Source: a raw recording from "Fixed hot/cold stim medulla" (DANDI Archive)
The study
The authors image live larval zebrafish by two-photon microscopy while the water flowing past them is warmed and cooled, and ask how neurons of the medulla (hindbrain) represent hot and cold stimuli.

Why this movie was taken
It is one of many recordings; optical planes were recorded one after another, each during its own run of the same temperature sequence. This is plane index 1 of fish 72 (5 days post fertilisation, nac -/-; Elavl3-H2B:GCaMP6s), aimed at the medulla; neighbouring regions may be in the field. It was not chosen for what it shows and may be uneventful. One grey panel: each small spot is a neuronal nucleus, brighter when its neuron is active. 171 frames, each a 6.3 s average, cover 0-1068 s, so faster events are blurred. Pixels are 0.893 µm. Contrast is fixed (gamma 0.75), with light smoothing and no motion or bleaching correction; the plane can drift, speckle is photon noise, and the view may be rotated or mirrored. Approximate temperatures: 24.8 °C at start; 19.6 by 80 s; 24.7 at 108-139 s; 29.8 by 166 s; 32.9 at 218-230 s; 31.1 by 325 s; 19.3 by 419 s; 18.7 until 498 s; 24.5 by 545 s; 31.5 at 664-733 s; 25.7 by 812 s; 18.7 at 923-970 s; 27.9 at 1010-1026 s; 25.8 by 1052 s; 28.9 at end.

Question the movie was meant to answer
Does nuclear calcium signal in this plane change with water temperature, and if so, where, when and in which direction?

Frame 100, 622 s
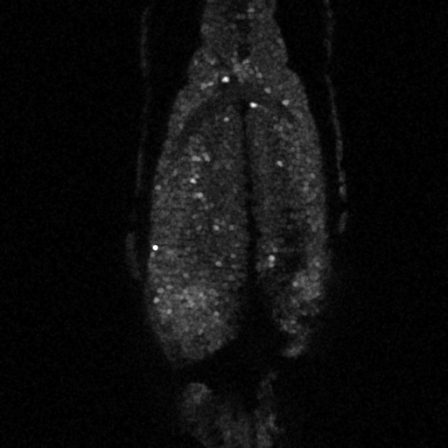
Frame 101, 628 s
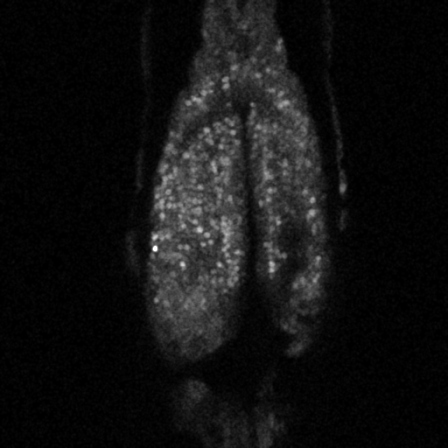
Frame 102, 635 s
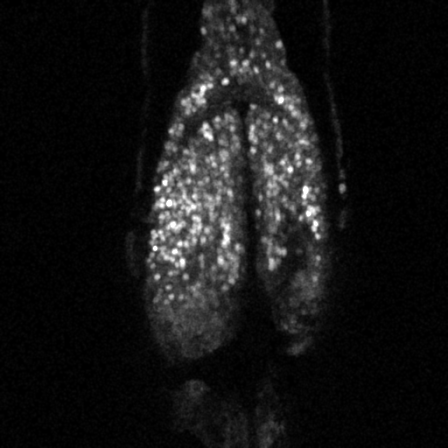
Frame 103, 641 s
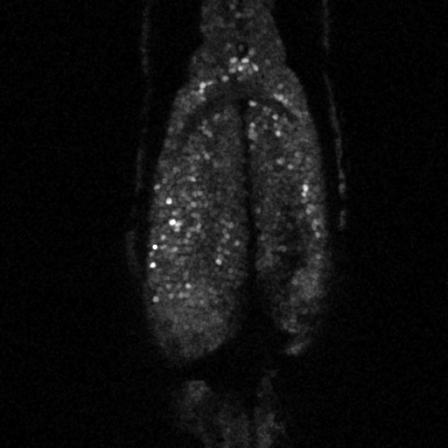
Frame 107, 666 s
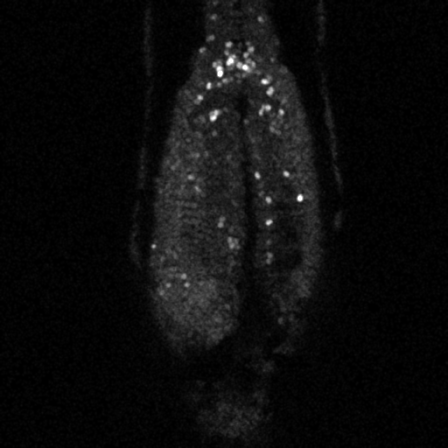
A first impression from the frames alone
One hindbrain-wide surge, two frames long, at the turn from neutral to warming. Seen: only scattered nuclei are lit at 622 s. Hundreds are lit at 628 s with smeared outlines, more at 635 s, and few at 641 s. Between 628 and 635 s the recruitment deepens most in the flanks, while medial rows are already clear at 628 s. Background: water turns warmer at about 629 s from about 25.5 C, so absolute heat cannot be the trigger. Earlier notes report similar lobe-sparing surges at warming onsets in a deeper plane of this fish. Inference: a small warming change triggers a struggle or brain-state event that cells of all thermal classes join. The warming that began near 141 s gave only a small medial flash, so recent history or arousal may gate it.

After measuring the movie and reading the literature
Brief hindbrain-wide burst, possibly a struggle
For about twelve seconds most of the imaged hindbrain of a young zebrafish, but not its broad-end lobe, lit up together while the tissue shifted, perhaps because the fish struggled; an equally wide burst in a second fish came while the temperature was steady, so warming is not required.

What cannot be tested comes first: there is no tail record and no unaveraged frames, so 'struggle' is an inference, and movement evidence is clear in only 2 of the 4 widest surges found.

Frames 101-102 hold the largest event of this recording. Mean tissue signal doubles from 0.093 to 0.198, then falls to 0.104; bright pixels go from about 1% to 30%, against 17% at the best cold response. The medulla rises by 155-197% while the broad-end lobes stay within 4%; 2 of 203 nuclei lie in the lobe zone, which holds 41 of 192 in the cold. The first reader saw this correctly.

A focus slip alone is unlikely. Lobe texture is kept until real drift later, the raw tissue mean exceeds anything in planes 4 and 7, and 79% of the spots in the next frame match those at the peak. Averaging 15 raw frames can smear outlines but not double brightness in one region only. The medulla did move: it jumps nearly 3 pixels, the largest step of the movie, and one skin edge stays shifted, though the lobes hardly step. In plane 4 of the same fish smear precedes most of the brightening, so there it is not a by-product of bright cells. Against this, fish 71 is equivocal, fish 88 shows no smear, and 6 of 7 smear peaks in this movie carry no surge. A struggle or arousal event remains the best account, at about 65%.

Warming is not needed: fish 71 had an equally wide lobe-sparing surge in a steady hold, about 50 s before warming. Nor is it enough: large surges lay near 4 of 40 warming onsets, and planes 7 and 14 show none at 628-641 s. Of the 4 widest surges, 2 began at a neutral-to-warm turn, 1 in a hold, 1 in slow cooling; among 45 breadth-selected events 13 fell in warming against 8.6 expected, p=0.058. A jolt from switching the flow would explain the onset-locked pair as well as warmth would.

That cells of all thermal classes join is not supported: cold-cell matches are at chance, warm-cell matches marginal.

No source paper was found. Large movement-linked hindbrain recruitment with this indicator is known (PMC12393609). What is left is lobe sparing in 4 of 4 measured events (3 planes, 2 fish), with the lobe's identity inferred from position. A practical point remains: one such surge can dominate a cell's trace and pass for a warming-onset response. Raw frames, tail tracking and temperature-neutral flow switches would decide.

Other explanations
1. Mechanical jolt from flow or valve switching (touch/lateral-line startle): about 15% as sole cause. For: 2 of the 4 widest surges begin in the frame at or just before logged warming onset, with little temperature change. Against: most switches give none; f71 fired mid-hold. No valve or pressure record.
2. Arousal or seizure-like synchrony without movement: about 10%. For: f71 and f88 smear weak or absent. Against: displacement in main and plane 4; signal near baseline by fr 104.
3. Direct response of warm-tuned neurons: about 5%. For: the timing here. Against: 4 of 40 onsets, f71 in a hold; the next-broadest warming transient in this movie has breadth 0.14 vs 0.75.
4. Motion/focus artefact alone: about 5%. Medulla did move and the planes between 1 and 4 were not viewed. Against: lobe texture kept, raw tissue mean 0.563 vs medians 0.302 and 0.253 in planes 4 and 7 (and below-0.52 maxima there), same nuclei fade.

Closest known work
Nearest: PMC12393609 (opened, passages): Elavl3-H2B-GCaMP6s two-photon imaging with tail tracking; struggles classified; about 20,000 tail-movement-associated neurons per brain, many hindbrain groups. Same: indicator, method, movement-linked large-scale hindbrain activity. Differs: no thermal stimulus, dopamine-cell ablation, 7-8 dpf, no single-event map and no lobe sparing in the passages read. Left as new: only the lobe-sparing pattern in 4 of 4 measured events and their occurrence in a thermal recording.
PMC12265949 (opened, passages): struggle-like swims with noradrenergic excitation of hindbrain motor circuits; visual futility, not temperature.
PMC12151342 (opened, passages): temperature level and change influence swim initiation; mixed temperature-motor neurons; no new imaging.
PMC6134141 (opened, passages): hindbrain swim maps; struggles excluded; some cerebellar cells fall silent during visual motion.
PMC13550772 (opened, passages): H2B-GCaMP6s hindbrain responses to taps; evoked startle, seizure context.
PMC4244806 (opened, passages): nuclear GCaMP3 kinetics.

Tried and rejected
- Warming as trigger: counts against it (4 of 40 onsets; f71 hold).
- 'Smear events cluster in warming' (16 of 32, 6.3 expected, p=0.0002): not relied on, as warming itself causes drift and smear. The '4 of 8 large smeared surges near onsets' (12% of time expected) shares this bias.
- 'Cells of all thermal classes join': not shown. Cold-cell match 17-18% (chance maximum 19%), warm-cell 29-32% (chance maximum 28-29%); cold positions at fr 102 .275 vs control maximum .278, warm .367 vs .303. Tissue deformation limits these tests.
- The breadth detector also picks up ordinary cold peaks (63-75 s), diluting its p value.
- History/arousal gating: too few events. Raw-frame order: not testable.
- Averaging: each frame averages 15 raw frames, so displaced positions blend; this can smear outlines and enlarge or merge spots, and turns a seconds-long burst into two frames, but cannot double the mean brightness with the lobe unchanged.

